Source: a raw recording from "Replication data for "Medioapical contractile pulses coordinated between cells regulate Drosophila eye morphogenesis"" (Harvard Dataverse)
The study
The authors film the apical surface of the retina in intact living Drosophila pupae during lattice remodelling, and ask what the actomyosin in the middle of a cell's apical face (medioapical, as opposed to junctional) does in eye morphogenesis. Each ommatidium has four central cone cells and two primary pigment cells, framed by secondary (edge) and tertiary (corner) lattice cells and bristles.

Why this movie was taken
It is one of several recordings in which a 740 nm two-photon laser was aimed at the medioapical network of one lattice cell, here a secondary one. The eye is wild type apart from the reporters (inferred). Grey is probably Utr-GFP (F-actin); a second recorded channel was not deposited. Single confocal plane, 180 frames 1 s apart (about 3 min), 0.099 µm per pixel, field about 33 by 29 µm. The laser fired after the 5th frame, about 4 to 5 s (the paper gives 6 s). The target is not marked. The 7th frame is black because the source was nearly blank. Straight black borders are probably from drift correction; brightness may change with bleaching or focus. Pupal age is not in the file.

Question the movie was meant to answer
After the laser is aimed at one secondary lattice cell's medioapical network, does that cell or its surroundings change in shape, apical area or F-actin, and how and when?

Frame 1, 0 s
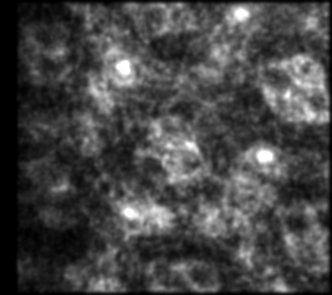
This is the apical surface of a living pupal retina, where neighbouring cells share adherens junctions and pull on one another. In each ommatidium, two broad primary pigment cells enclose four cone cells, while secondary and tertiary lattice cells and bristles form the shared frame. Beneath each apical membrane, actin filaments crosslinked and pulled by myosin II form a medioapical network. In other epithelia such networks assemble and disassemble in pulses, drawing the junctions inward as they contract; lattice cells are known to pulse during remodelling, helping set their narrow final shape. Disrupting this network in one secondary cell tests whether it holds the apical area down: if it does, the cell should expand as its neighbours' pull goes unopposed.

The tissue is still unperturbed. F-actin, probably reported by Utr-GFP, is rich in the compact central cluster, which I read as cone cells, and in similar clusters of neighbouring ommatidia. The darker surround fits primary cells, crossed by only faint filaments. Four intense foci between ommatidia are probably the densely packed actin of bristle cells, and the patchy meshwork beside them probably belongs to lattice cells. Most junctions are not crisp in this plane, but one rounded patch of meshwork beside a bristle is enclosed by a faint F-actin outline, about 3.5 µm across and 10 µm² in area. It is probably one lattice cell's apical face. Nothing yet shows which cell will be the target.

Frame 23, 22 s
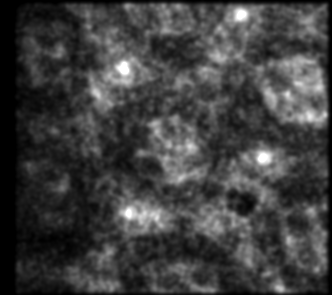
The laser has probably opened the medioapical F-actin network of the lattice cell next to one bristle, most likely the targeted secondary cell, and the remaining network is pulling back. Its fairly continuous meshwork is intact at 4 s. By 5 s it has a gap roughly 1.5 µm across, about what the focused laser could destroy directly, which then widens to about 3 µm by 22 s, mainly toward the central ommatidium. Bleaching alone should fade or refill as actin and reporter exchange, so this growth over seconds favours recoil: myosin in the uncut strands probably keeps contracting with nothing to hold it on the cut side. Continuing actin disassembly, or a membrane dipping out of this single plane, could also enlarge it.

The gap is a hole in the network, not the cell's apical area. The faint F-actin outline around the patch, probably the cell's border, is the better guide, and it has already grown from about 10.3 to about 11.4 µm². That is what is expected if the medioapical network had been holding the border in, though the outline is not a junction marker. The neighbouring bristle and cone-cell cluster barely move, so the disturbance is local. No actin has yet refilled the gap.

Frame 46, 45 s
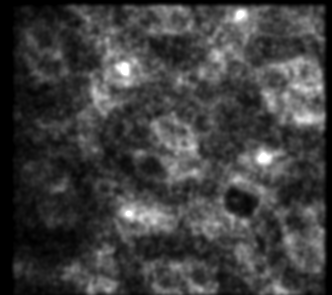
The target cell keeps relaxing outward, while the opening in its medioapical network nears a limit. The last strands crossing the gap at 22 s are gone by 26–30 s, apart from one faint speck, and it widens more slowly, from about 3 to 3.5 µm by 45 s. Fast opening followed by slowing fits recoil of a stretched, viscous network, whose tension dissipates as the remaining actomyosin retracts or reaches firmer anchorage. That anchorage may be the cell's border: the gap edge has closed in on the faint F-actin outline on most sides, leaving a wider strip of network toward the bristle.

The outline itself has reached about 12.3 µm², roughly 20% more than before the laser, mostly by moving into the neighbouring primary cell's side. If it marks the junctions, the cell's apical face is expanding after losing its medioapical tension, as cells of the Xenopus embryo do when their medial-apical actin is cut (PMC6424563). One cell's natural pulse, or a focus change, could contribute.

The interior remains largely empty 40 s after the laser, so repair has not visibly begun; local membrane damage or a membrane below this plane could also keep it dark. The bristle has not been displaced. The cone cells' actin looks more ring-like by 41–45 s, which could be a slight focus change rather than a response.

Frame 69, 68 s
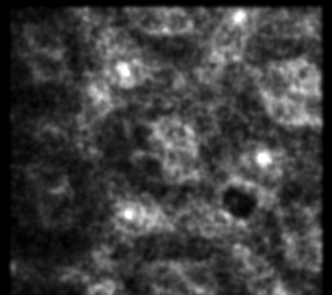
The target cell's opened network has reached a plateau: the gap stays about 3.5 µm across from 45 to 68 s, its edges hardly retracting further and not closing. The F-actin outline around it also slows, growing only from about 12.3 to 12.8 µm². Recoil has therefore nearly stopped, either because tension in the remaining actomyosin is spent or because the cell's border and neighbours now balance it. F-actin in the bristle-facing rim begins to strengthen gradually, by roughly a tenth, but the gap does not narrow, so this is not an effective purse string.

The interior stays almost empty a minute after the laser. A faint speck of actin persists in one place within it, perhaps a remnant still attached to the surface. In other cells, cortical actin often turns over within tens of seconds, so the delay suggests that local assembly is impaired, or that the membrane is damaged or out of plane.

The bristle holds its position. The cone cells' ring-like actin has returned to a patchy mesh, and faint strands across the primary cell come and go, so I read both as ordinary turnover or focus changes rather than responses to the laser.

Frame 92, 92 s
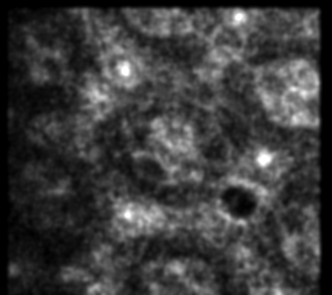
The target cell's opened network remains in balance, but its edge is being reorganised. The gap has hardly widened since 68 s, at about 3.5 µm, yet its angular outline becomes rounder from about 83 s, and by 92 s the F-actin rim is more continuous, including on the side away from the bristle. Rounding is what one expects if tension evens out along a connected rim, perhaps as retracted filaments become crosslinked. An early repair ring is possible, but the gap isn't shrinking, so the rim shows no net closure; a slight focus change could also sharpen it. The enclosing F-actin outline, probably the cell's border, holds near 13 µm², about a quarter above its starting area, so the cell neither keeps expanding nor recovers. The interior stays nearly empty almost 90 s after the laser, strengthening the case against simple bleaching.

Elsewhere, actin shows no coordinated shift toward or away from the gap. In the neighbouring ommatidium's cluster, probably cone cells, a bright strand and thinner patches keep their places while finer strands flicker, which fits ordinary medioapical turnover on a more stable pattern. The bristle holds still, so there is no sign of large-scale tissue recoil.

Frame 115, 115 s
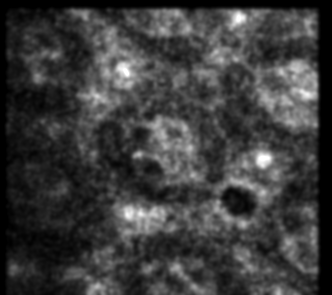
The target cell's opened network stays in mechanical balance while its border slowly reinforces: from 92 to 115 s the gap holds at about 3.5 µm, with no net retraction or closure. Its F-actin rim keeps its strength and becomes more even around the gap, its weakest stretches filling in, although single patches flicker on the side away from the bristle. Retracted network turning over and collecting along the edge could do this, as could actin assembling along the cell's border once the medioapical network no longer carries the load. It could still be a repair ring, but one that does not close. The enclosing outline edges up to about 13.3 µm², so the cell has not pulled its apical face back in.

The neighbouring ommatidium's cluster, probably cone cells, offers only a limited contrast. Thin patches there persist through these 23 s beside a bright strand, so actin-poor areas can last in undamaged cells too. They are much less empty than the gap, however, which stays almost bare nearly two minutes after the laser. That suggests the target's apical cortex can't assemble actin normally, or has left this plane. Nearby bristles stay put.

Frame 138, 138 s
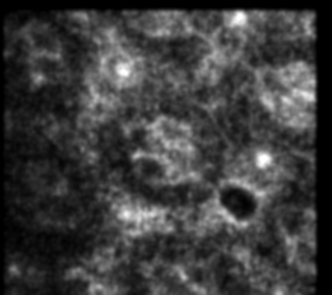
The target cell keeps its medioapical opening while the surrounding F-actin rim continues to strengthen. The rim is nearly continuous at 119–123 s and stronger still by 138 s, especially along the edge away from the bristle. This slow build-up is what a repair ring or reinforced cell border would show. The gap becomes slightly more oval but doesn't shrink, and the enclosing outline stays near 13 µm², so the rim still isn't producing net closure or pulling the apical face in. Filaments may be gathering and aligning along the edge under uneven tension from the surrounding network. However, fine straight strands or junction segments also appear beyond the cone cells by 138 s, so a small focus change may contribute to the sharper rim.

The neighbouring ommatidium's cluster, probably cone cells, goes on remodelling mildly: its thin patches fill slightly by about 125 s and thin a little again by 134 s. This fits intact actin turning over without losing its pattern, while the target's interior stays almost empty apart from its persistent speck. The bristle stays in place.

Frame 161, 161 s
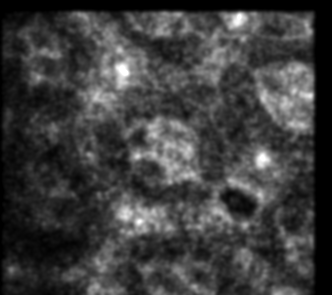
The target cell's opened network is beginning to give a little, though this falls short of repair. From about 149–153 s the gap loses its smooth oval outline, and by 161 s it is more angular and slightly narrower across its short axis, about 5% smaller in area, while its long axis stays near 3.7 µm. The F-actin rim, at its strongest until about 149 s, fades and becomes patchier, most on the side away from the bristle, so a tightening purse string is unlikely. The enclosing outline does not shrink either, staying at 13–13.6 µm², so the narrowing comes from the network's inner edge and not from the apical face being drawn in. Actin spreading inward from the fading rim would explain both changes; a small focus shift could contribute, since the neighbouring cone-cell cluster's border sharpens at the same time. The interior remains nearly empty, with only its faint speck.

The central cone-cell cluster also shows that an actin-poor area need not mean damage: two such areas on its side away from the gap persist throughout these 23 s. They are less empty than the gap, however, and may reflect cell-to-cell differences. Bristles stay put.

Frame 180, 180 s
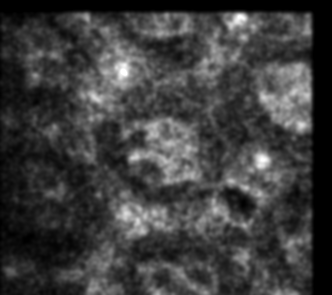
The target cell's medioapical network stays open to the end of the recording, but its edge is slowly filling in. The narrowing that had begun by 161 s continues without reversing: the gap's short axis falls from about 2.4 to 2.2 µm and its area by about a tenth, while its long axis holds. The inner edge moves in mainly from the side away from the bristle, where dim F-actin greys the margin through the 170s and by 177–180 s leaves the darkest part as a slanted strip. The rim on that side weakens as its margin greys, which fits actin spreading or assembling inward from the rim; a membrane tilting back into this plane would look similar. A closing purse string should do the opposite, brightening and drawing in, but the enclosing outline remains at about 14 µm².

In the central cone cells, an actin band is strong by 174 s beside an actin-poor area that persists, consistent with ongoing remodelling.

Overall, the movie shows a local opening within a second or so of the laser, a long plateau, and a slow partial filling of the margin at the end, with nearby bristles staying put. The F-actin outline round the target grew early, by roughly a fifth in 40 s, and never returned, so the cell's apical face probably expanded; without a junction marker this remains an inference.

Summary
Lattice and primary cells share apical junctions, while medioapical actomyosin beneath each apical membrane can pull those junctions inward. At 0 s, F-actin (probably Utr-GFP) is rich in the cone cells and forms a meshwork in the lattice region beside one bristle, enclosed by a faint outline of about 10.3 µm², probably one cell's border. The laser fired at about 4–5 s. By 5 s this meshwork, probably the targeted secondary cell's, has a gap about 1.5 µm across, which reaches about 3 µm by 22 s and 3.5 µm by 45 s. Fast opening that slows fits recoil of a tensed, viscous network, though spreading actin loss could look similar. The enclosing outline grows with it, to about 12.3 µm² by 45 s, then creeps to 13 µm² by 92 s and about 14 µm² by the end. From 45 to about 149 s the gap holds near its full size; it rounds from about 83 s, and its F-actin rim strengthens slowly, peaking at about 138–149 s, without closing it. After about 150 s the rim fades and the gap narrows by some 15% as dim actin fills the margin away from the bristle: perhaps early refilling, or a membrane returning to this plane. Bristles keep their spacing to within about 3%.

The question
Largely answered for F-actin, tentatively for area. F-actin changes clearly and locally: the meshwork is intact at 4 s, open at 5 s, near its maximum by 45 s and still open at 180 s. The cell's probable apical outline expands by about 10% in the first 20 s, 20% by 45 s and 25–30% from about 90 s onward, mostly toward the central ommatidium's primary cell, and does not recover. That fits medioapical tension normally holding the apical face in, as in Xenopus embryonic epithelium, where cutting medial-apical actin makes cells open apically (PMC6424563). It is inferred from an F-actin contour, which may not lie exactly on junctions, in one cell that could also have been pulsing. The surroundings give way only next to the outline: bristles and more distant cells show no coordinated displacement. Sister recordings of another secondary cell and a tertiary cell also show a gap at 5 s that widens for tens of seconds and is still open at 180 s. A single plane and an unmarked target leave membrane damage possible.

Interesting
1. The rim gains F-actin for over a minute without contracting (about 68 to 149 s), then fades as the margin greys. Border actin may be reinforced once the medioapical network is lost, or a repair ring may stall and then feed actin inward. I'm confident of the rise and fall, unsure of the cause. Imaging myosin and E-cadherin together, with a membrane marker to check for damage, would separate these; longer recording would show whether the late greying is repair.

2. One actin-poor area in the central cone-cell cluster lies in nearly the same place throughout (0, 45, 92, 138 and 180 s), edged by a band that strengthens from about 115 s. It may mark a cone cell with a sparser medioapical network. Confident that it persists, less sure what it is. Junction-labelled z-stacks in unablated eyes would test this.

3. The bristle focus across the lattice from the target fades markedly by 180 s, while the one nearest the gap stays bright. Actin may be remodelling there, but tilt or uneven focus drift is more likely. Low confidence; z-stacks with unablated controls would decide.

